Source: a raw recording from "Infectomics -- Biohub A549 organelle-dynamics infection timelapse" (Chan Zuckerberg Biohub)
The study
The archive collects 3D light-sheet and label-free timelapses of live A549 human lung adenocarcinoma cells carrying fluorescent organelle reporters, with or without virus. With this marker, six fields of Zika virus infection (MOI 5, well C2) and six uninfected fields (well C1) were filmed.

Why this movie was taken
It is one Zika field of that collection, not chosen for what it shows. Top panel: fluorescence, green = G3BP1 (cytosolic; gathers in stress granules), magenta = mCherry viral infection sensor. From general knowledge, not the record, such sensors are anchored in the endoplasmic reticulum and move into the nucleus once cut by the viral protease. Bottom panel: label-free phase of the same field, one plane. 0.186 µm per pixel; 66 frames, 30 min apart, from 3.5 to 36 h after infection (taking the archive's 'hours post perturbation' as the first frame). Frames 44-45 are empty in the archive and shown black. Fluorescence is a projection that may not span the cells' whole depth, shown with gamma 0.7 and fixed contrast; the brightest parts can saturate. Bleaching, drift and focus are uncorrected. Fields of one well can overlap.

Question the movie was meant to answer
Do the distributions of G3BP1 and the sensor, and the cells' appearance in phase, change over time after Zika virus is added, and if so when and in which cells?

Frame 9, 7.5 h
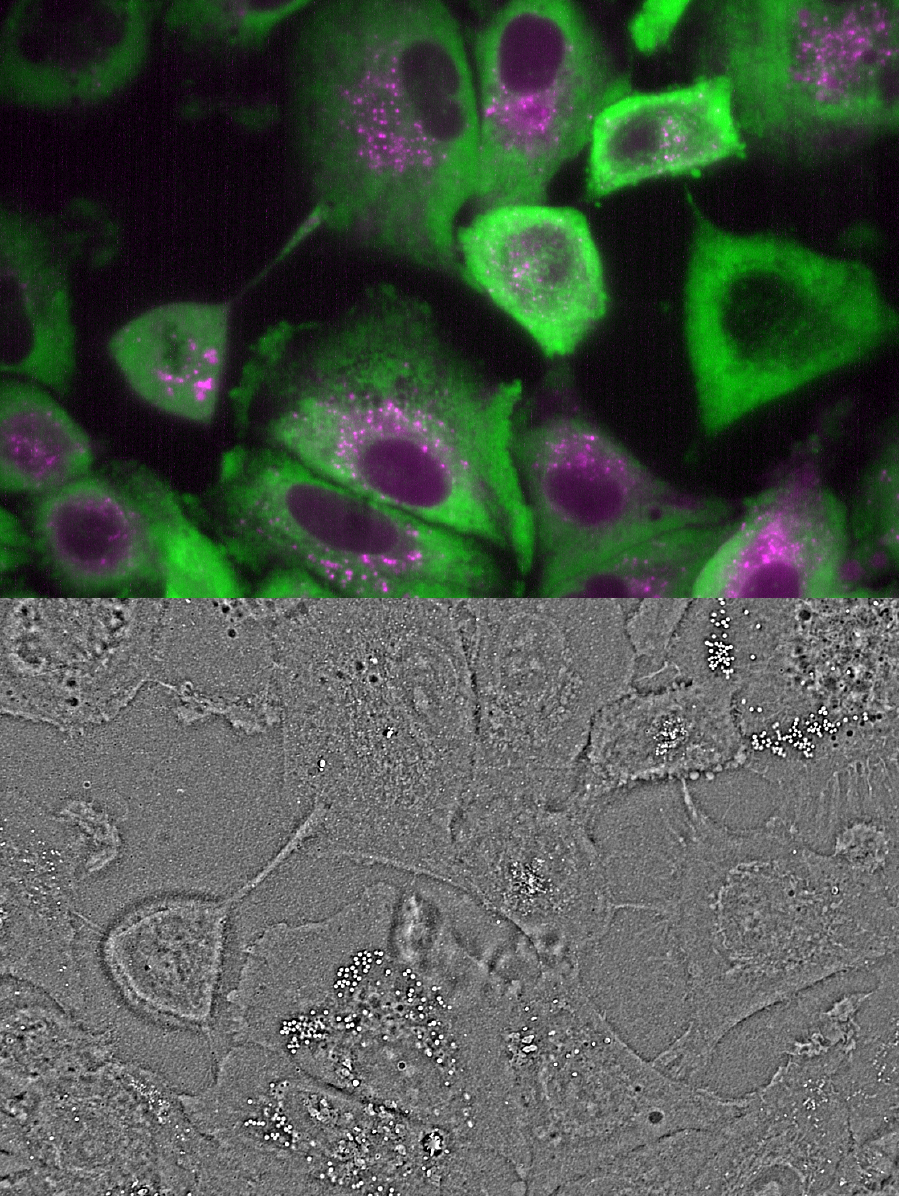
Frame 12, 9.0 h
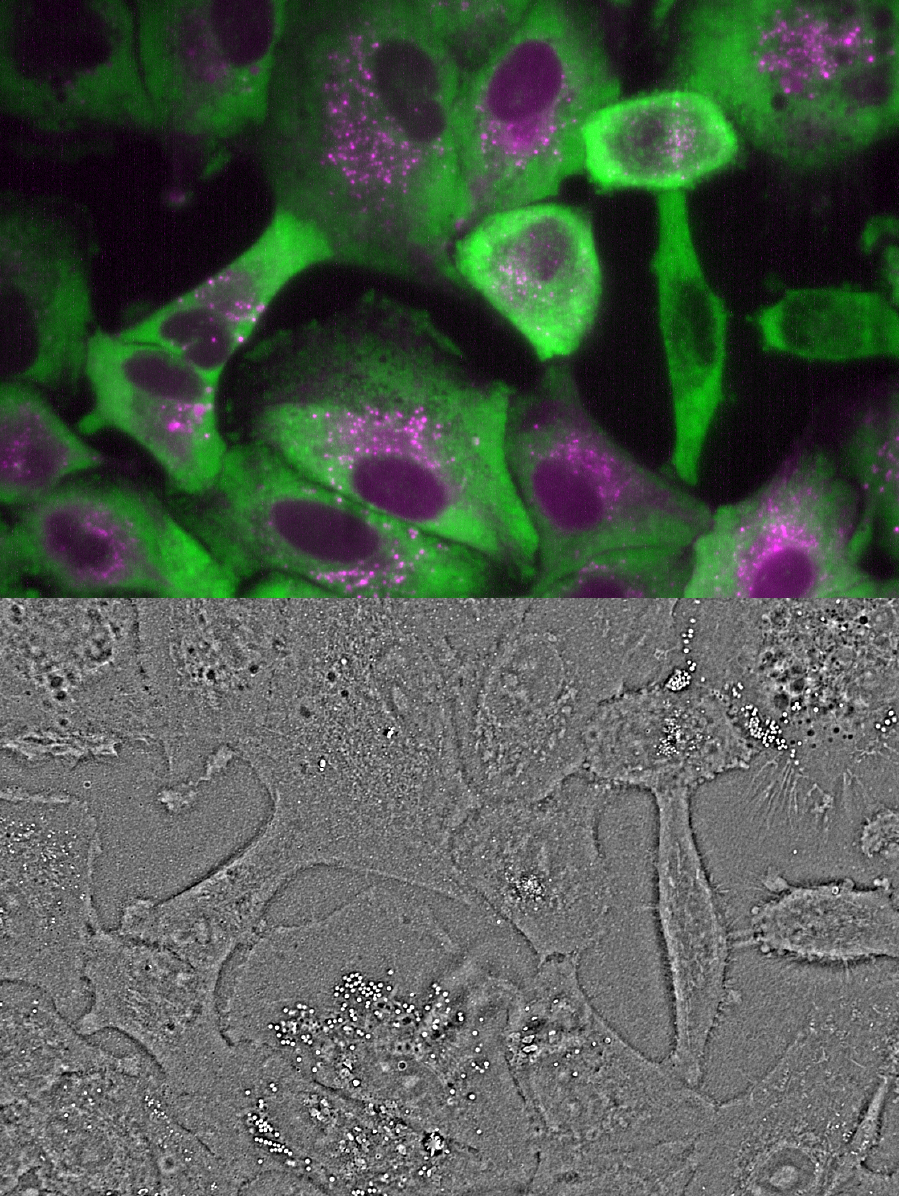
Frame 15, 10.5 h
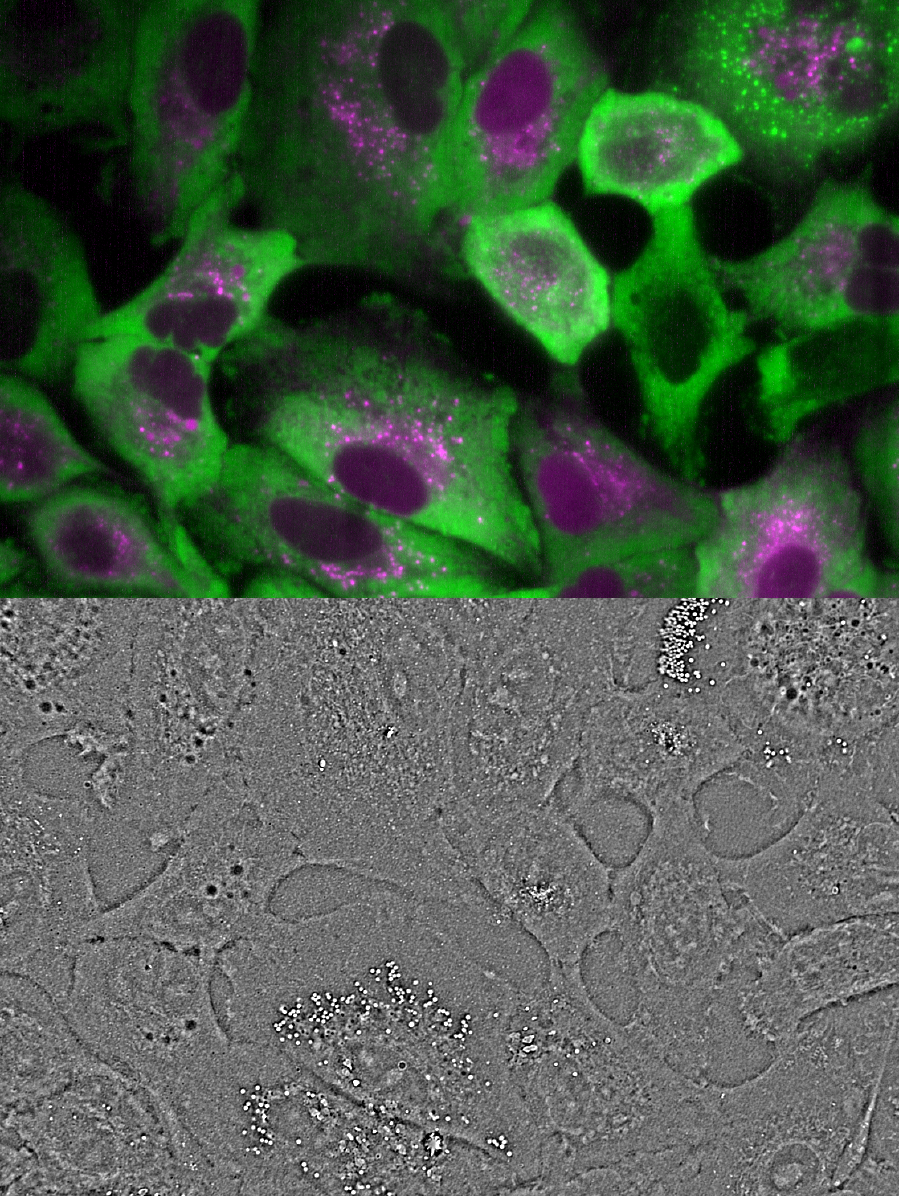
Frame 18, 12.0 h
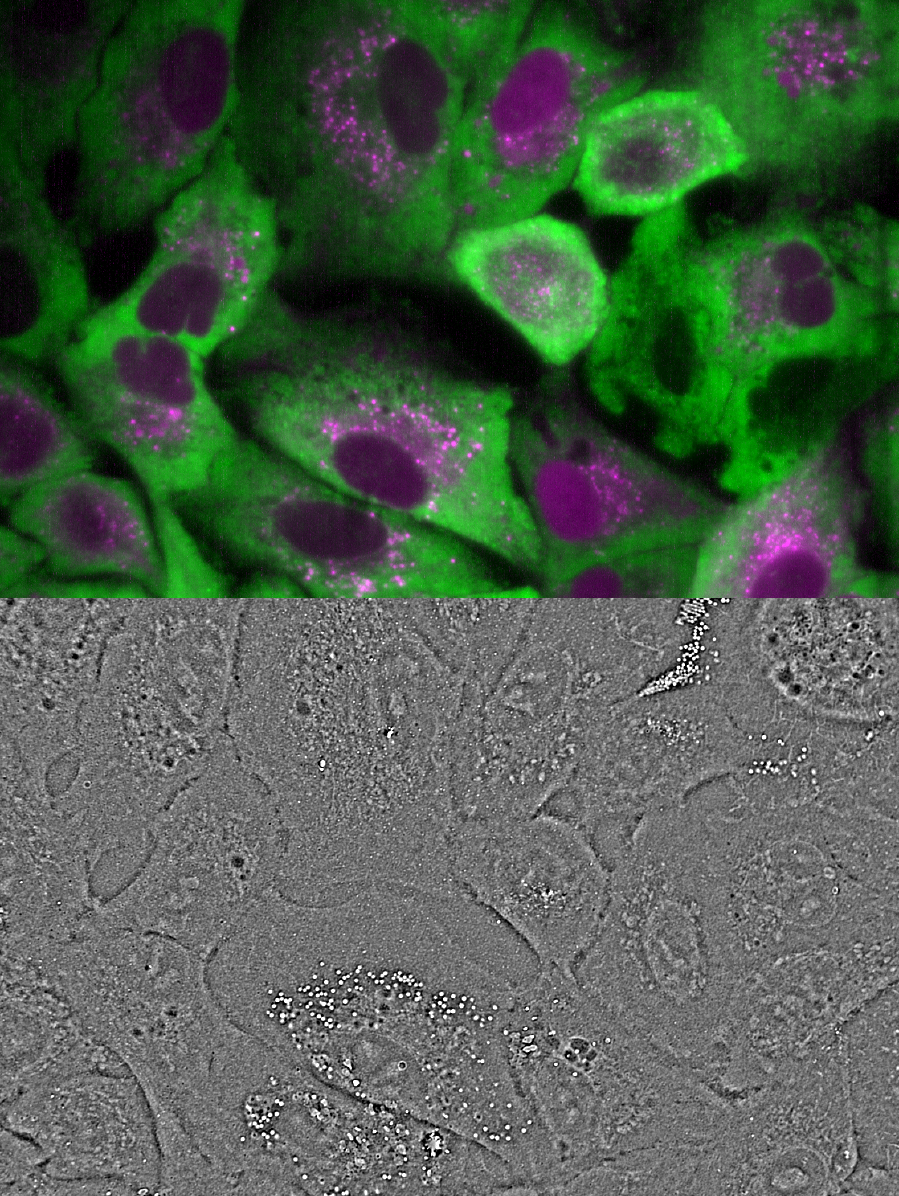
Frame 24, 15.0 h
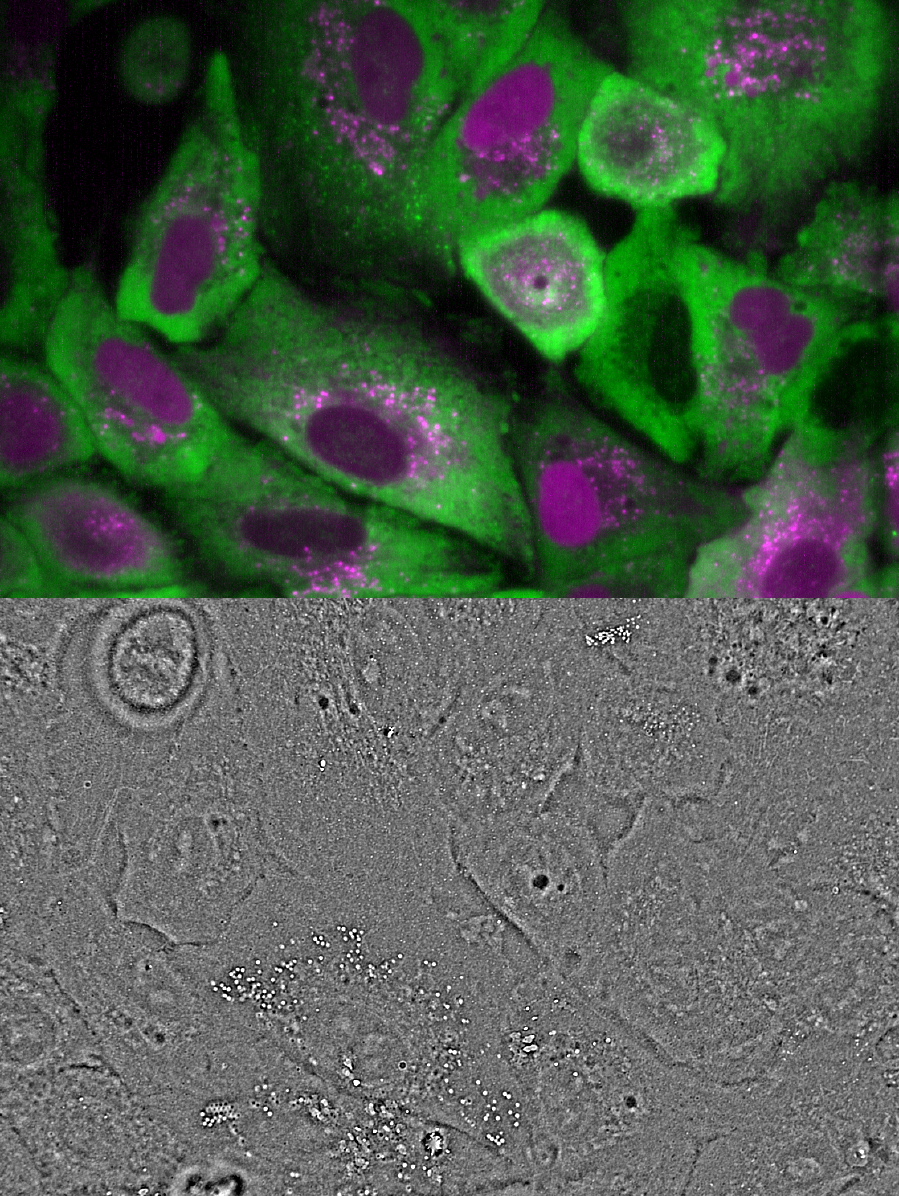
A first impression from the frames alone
A single 1.5-hour stress-granule pulse occurs in the one cell that clearly has multiple nucleus-like bodies. Frames: G3BP1 is diffuse at 10.0 h, forms many bright foci by 10.5 h, coarsens and is diffuse again by 12.0 h, with no clear second wave through 36 h. The same cell carries several round bodies filled with uniform sensor. Known: the integrated stress response has negative feedback, and micronuclei can leak nucleic acid that innate sensors detect. Inference: the trigger could be incoming viral RNA that this cell controlled, or an intrinsic stress linked to abnormal nuclei. Either would make it a different event from the lasting foci elsewhere.

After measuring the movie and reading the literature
Brief granule burst in one giant infected-well cell
In one giant multinucleated cell in a Zika-treated well, a stress-granule protein gathered into about 90 dots around 10.5 hours and was diffuse again within about two hours; the virus sensor later rose in that cell's nuclei, but what caused the burst was not tested.

The tests that would establish cause cannot be run: there is no TIA1, p-eIF2α, dsRNA or DNA marker, no PKR knockout, and only one event. What follows is one pulse in one cell, in 1 of 3 Zika movies and 0 of 3 uninfected ones.

That cell is very large and vacuolated. Its G3BP1 spots went from 2 at 10.0 h to 86 at 10.5 h, 91 at 11.0 h, 24 at 11.5 h and 4 at 12.0 h, with no later wave in the recorded frames. Thirty-minute sampling bounds the visible duration between 1 and 2 h. Neighbours stayed diffuse. The projection may miss depth, but the cell's mean G3BP1 held after clearance, so it did not simply leave the slab. Coarsening is visible, yet object area did not grow measurably.

The first reader's reading is weakened in two places. Several small magenta 'nucleus-like bodies' at the pulse are dark in phase (32-72 against a mean of 113), so probably vacuoles; multinucleation rests on other bodies that become obvious later. And the sensor in the presumed nuclei rose after the pulse, from about 0.05-0.10 to 0.18-0.28 at 24 h and 0.32-0.63 at 32 h, which argues against a controlled infection. The 24 h value lies within the uninfected range; the 32 h values mostly exceed its 90th percentiles (0.14-0.30) but overlap rare outliers up to 0.59. The bodies were not tracked individually.

Multinucleation is not shown to be the cause. Multilobed and binucleate cells are common in the uninfected movies without a comparable burst, where the largest block-wise rise was +26 spots against +148 here. None was matched for size and vacuolation, so this comparison is weak. A mononucleate neighbour switched from 0 to 43 spots at 15.0 h and then retained foci. The two other Zika movies opened show mainly persistent foci, with no second complete pulse recognised.

An infection-linked transient stress-granule episode is my best guess at about 45%; unrelated stress in an abnormal cell is close behind at 37%, since large vacuoles filled its lamella two hours earlier and the sensor was still low.

The record has no paper. The nearest opened work followed assembly, disassembly and reassembly of granules in RNase L-knockout A549 given dsRNA (PMC7008361); wild-type A549 are said to form RNase L-dependent bodies instead (PMC10830107). What remains new is a single instance in a Zika-treated cell, and a lead: one cell cleared its foci, one neighbour kept them.

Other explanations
1. Stress in an abnormal, vacuolated giant cell, unrelated to virus (about 37%). For: large vacuoles fill its lower lamella at frame 11, 2 h earlier; sensor low at the pulse. Against: no burst in uninfected multilobed or binucleate cells, but none was matched for size and vacuolation.
2. RNase L activation cleared stress granules (about 5%). For: known in A549 (PMC7008361). Against: small residual foci would be expected; the count returned to baseline.
3. Micronucleus nucleic-acid leakage (about 5%). Against: several apparent micronuclei are phase-dark vesicles. No cGAS or DNA marker, so untested.
4. Abortive infection that the cell controlled (about 5%). Against: later sensor rise, with the overlap noted.
5. Imaging or projection artefact (about 3%). Against: three consecutive frames, neighbours unaffected, ROI mean held.

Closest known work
PMC7008361 (opened, passages) is the nearest: live imaging of A549 given dsRNA; RNase L-knockout cells assemble, disassemble and reassemble stress granules, scored per cell with and without GADD34; wild-type cells form small RNase L-dependent bodies. Same: A549, single-cell disassembly. Differs: poly(I:C), genotype, PABPC1 reporter, no virus. Left as new: only one instance in a Zika-treated, multinucleate A549 cell with a later sensor reading.
PMC10830107 (opened, passages): stress granules in Zika- or West Nile-infected RNase L-knockout A549, fixed at 24 h; says wild-type A549 form only RNase L-dependent bodies with dsRNA, which sits awkwardly with stress granules here if these cells are wild-type.
PMC6613768 (opened, passages): Zika limits stress granules; passages seen give no single-cell time course.
PMC8857493 (abstract opening only): flavivirus uses VCP-NPL4 to dissolve stress granules.
PMC8976915 (abstract opening only): paracrine granule-like structures in bystander cells; a lead.
Oscillating stress granules in hepatitis C infection are recalled only; two searches did not return that paper.

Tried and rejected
A first detector with an absolute threshold counted cytoplasmic texture (hundreds per frame in every movie) and was dropped; a second gave no output; one call failed on a missing module. The contrast-relative detector recovers the visible pulse but also counts edge blebs and some sensor-positive puncta. It gave smaller jumps in controls (at most 22 to 46 and 12 to 38 in one movie at frame 30), judged not a burst only at low magnification. Nuclear sensor readings are approximate and the nuclei were selected automatically.
Disclosure: two further Zika movies (other2, other4) were already decoded in the sandbox though not opened by me; my directory loop processed them and view_frames refused them. They are excluded from all counts and conclusions.
Enrichment of pulses in multinucleate cells cannot be tested with one event.

